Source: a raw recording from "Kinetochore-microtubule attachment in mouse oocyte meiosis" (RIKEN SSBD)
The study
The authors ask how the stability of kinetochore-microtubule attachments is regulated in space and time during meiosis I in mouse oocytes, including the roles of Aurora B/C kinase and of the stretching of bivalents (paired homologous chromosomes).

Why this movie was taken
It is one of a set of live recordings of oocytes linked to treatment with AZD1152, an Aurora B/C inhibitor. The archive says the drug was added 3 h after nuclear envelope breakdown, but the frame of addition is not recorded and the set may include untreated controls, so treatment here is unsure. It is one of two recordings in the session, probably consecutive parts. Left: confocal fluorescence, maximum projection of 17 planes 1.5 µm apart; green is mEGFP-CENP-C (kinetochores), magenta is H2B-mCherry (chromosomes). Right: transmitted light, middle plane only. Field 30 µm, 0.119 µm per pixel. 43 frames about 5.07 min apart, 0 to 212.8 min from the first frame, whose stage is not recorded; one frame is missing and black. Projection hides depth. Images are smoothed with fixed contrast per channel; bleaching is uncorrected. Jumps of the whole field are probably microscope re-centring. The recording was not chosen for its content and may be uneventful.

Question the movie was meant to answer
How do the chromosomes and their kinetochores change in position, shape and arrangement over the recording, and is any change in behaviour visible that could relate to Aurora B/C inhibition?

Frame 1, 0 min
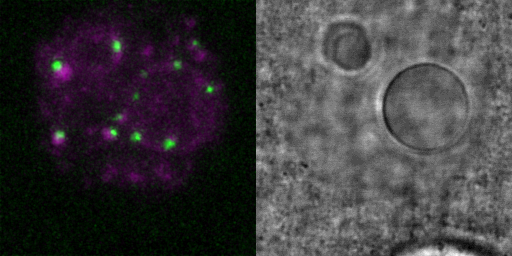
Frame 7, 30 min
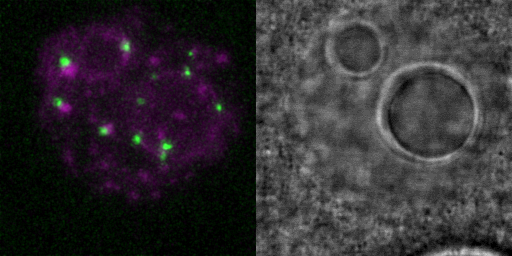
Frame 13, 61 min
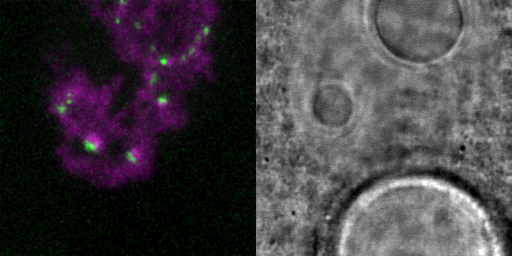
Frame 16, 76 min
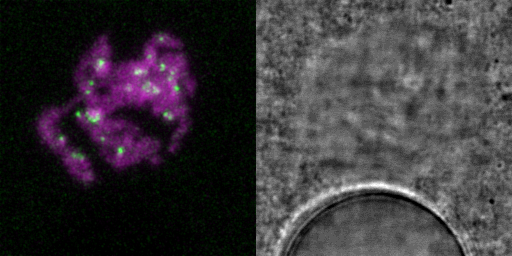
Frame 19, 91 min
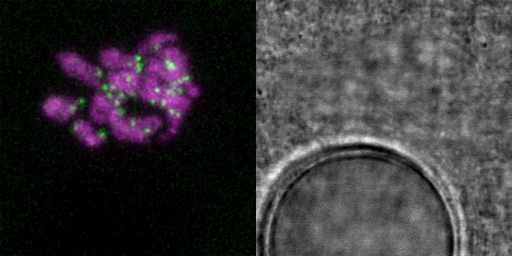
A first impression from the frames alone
The oocyte starts without a bright perinucleolar chromatin ring, then becomes surrounded-nucleolus-like just before breakdown. Seen: from 0 to 51 min H2B is spread through the nucleus with separate dense patches, several away from the large nucleolus, and no bright H2B ring encloses either nucleolus. By 66-71 min the contracting chromatin forms a shell around the large nucleolus, with roughly a dozen CENP-C foci around it; by 76 min nucleolus and shell have collapsed. Known: fully grown mouse oocytes range from non-surrounded (NSN) to surrounded nucleolus (SN), and NSN oocytes are on average less competent and progress through meiosis less well. Inference: this oocyte may have resumed meiosis from an NSN-like or intermediate state and gained its perinucleolar shell only by condensation. That could explain its slow progress toward opposing pull compared with the companion recording, independently of AZD1152. The notes do not classify the starting state.

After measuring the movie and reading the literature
Egg nucleus had a faint ring all along
In one mouse egg, the nucleus that seemed to lack a DNA shell around its nucleolus already had a faint one at the first frame, and that shell later brightened only in step with the rest of the condensing chromosomes.

Limits first. Only projections were available, with no DNA dye or transcription assay, so NSN (dispersed) or SN (nucleolus-surrounding) class cannot be assigned directly. The main claim rests on one oocyte.

The first reader proposed that this oocyte began without a perinucleolar shell, gained one just before breakdown, and was therefore slow. Neither half of that change survives measurement.

A thin H2B ring outlines both nucleoli from frame 1 once gain is raised. At the unfitted transmitted-light circle of the large nucleolus, the rim exceeds the brighter of inside and outside by 1.21-1.45 in 6 of 6 frames. It beats a searched null in 5 of 6; frame 6 fails narrowly. The display hides it because contrast is fixed by the far brighter condensed chromosomes. Projection could mimic or blur a rim, but exclusion alone should not make it brighter than both sides.

The two other nucleus-stage movies bracket this. L1, with chromatin hugging its nucleoli, has rings (1.22-1.65), though its right nucleolus fails one null at frame 5. L19 gives 0.88-1.09 in 5 of 5 frames at unfitted circles. With equal search it beats its null in only 1 of 5, although an earlier score beat null in 6 of 7; a very weak ring there is not excluded.

Nor does a shell clearly form later. Absolute rim brightness rises from 32-42 to 57-68 at 61-71 min, but relative to the whole nucleus it stays about 1.4 (1.40 at frames 1 and 15; maximum 1.56). CENP-C foci at the rim increase with total foci, and their fraction shows no clear trend, 0.27-0.48. The change is general compaction with centromere clusters resolving, then nucleolus loss by 76 min.

The state best fits an intermediate class defined in PMC10380668. PMC4016838, the nearest film, reports breakdown about 17 min and plate formation about 40 min later in NSN oocytes. Nothing here goes beyond another example.

On speed, nucleoli vanish at about 41 min in L1, 76 min here, and persist at 213 min in L19. The order follows ring strength in 3 oocytes, too few to test. Aligned to nucleolus loss, spreading is about 30 min later here, yet hulls match at +27 frames (354 and 352 µm²). L1 is more plate-like then (1.44 against 1.12) and has more stretched bivalents. Some residual lag is therefore seen; its cause is untested.

AZD1152 is an unlikely cause, by inference: its stated addition, 3 h after breakdown, falls after the recording ends. The source paper was not retrievable, and its abstract does not address nuclear configuration.

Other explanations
1. True NSN start with the shell gained only before breakdown (first reader). About 8%. Against: ring at frame 1, and no rise in rim/nucleus mean (1.40 at frames 1 and 15). For: ring is faint and frame 6 fails the searched null.

2. Fully SN oocyte dimmed by display scaling. About 10%. For: ring around both nucleoli, and scaling does hide it. Against: H2B fills the nucleus (fill 0.89) and chromocentres lie off the nucleoli, unlike L1, whose chromatin is retracted onto them.

3. Ring is nucleolar exclusion or a projection effect. About 7%. Against: rim exceeds both inside and outside; exclusion alone would not give this, and L19 shows exclusion with rim/outside only 1.03-1.13. Untestable without single planes.

4. AZD1152 caused the lag. About 5%. Against: archive gives addition 3 h after breakdown; the movie ends 137 min after nucleolus loss. The addition frame is unrecorded, so this is inference.

5. Residual lag from starting chromatin state, spindle orientation, injection, expression level or ordinary variation: cannot be separated with 2 oocytes.

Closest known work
Nearest opened: PMC4016838 (Belli 2014), time-lapse of Hoechst-stained SN and NSN mouse oocytes. Same: chromatin reorganisation through breakdown; breakdown about 17 min and the metaphase plate about 40 min later in NSN. Differs: two classes only and no CENP-C; its SN chromatin condenses abruptly around the nucleolar area, which I did not measure here as a selective gain.

PMC10380668 (opened at passages): defines pSN and class GV2, which fits this oocyte. Differs: a classification review; the passages read are not a live record.

PMC8082495 (opened at passages): H2B-mCherry with fibrillarin-GFP; NSN oocytes have a lower breakdown rate. Differs: no kinetochores in the passages read.

PMC11503394 (abstract only): perinucleolar rim review.

Left as new: nothing beyond one more example, followed with CENP-C.

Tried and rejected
- My first reading, that the shell strengthens 1.5-2-fold: dropped as a selective change, because rim/nucleus mean stays about 1.4.
- My first reading of the CENP-C rise at the rim: dropped as enrichment, because the fraction in the band is 0.27-0.48 throughout with no clear trend.
- Unequal main/L19 comparison: repeated with equal treatment; the difference narrows but holds at unfitted circles. An attempt at this returned no output.
- Global rim/inside ratio as classifier: L19 also scores 1.1-1.4 from exclusion.
- Automatic counts of stretched bivalents: touching bivalents merge; hull and anisotropy used, rods judged by eye.
- Hough circles failed in L1; starting circles set by eye.
- Saturation: none in main or L1 red at the frames checked.
- Exact breakdown frame unreadable; nucleolus loss used as time zero.

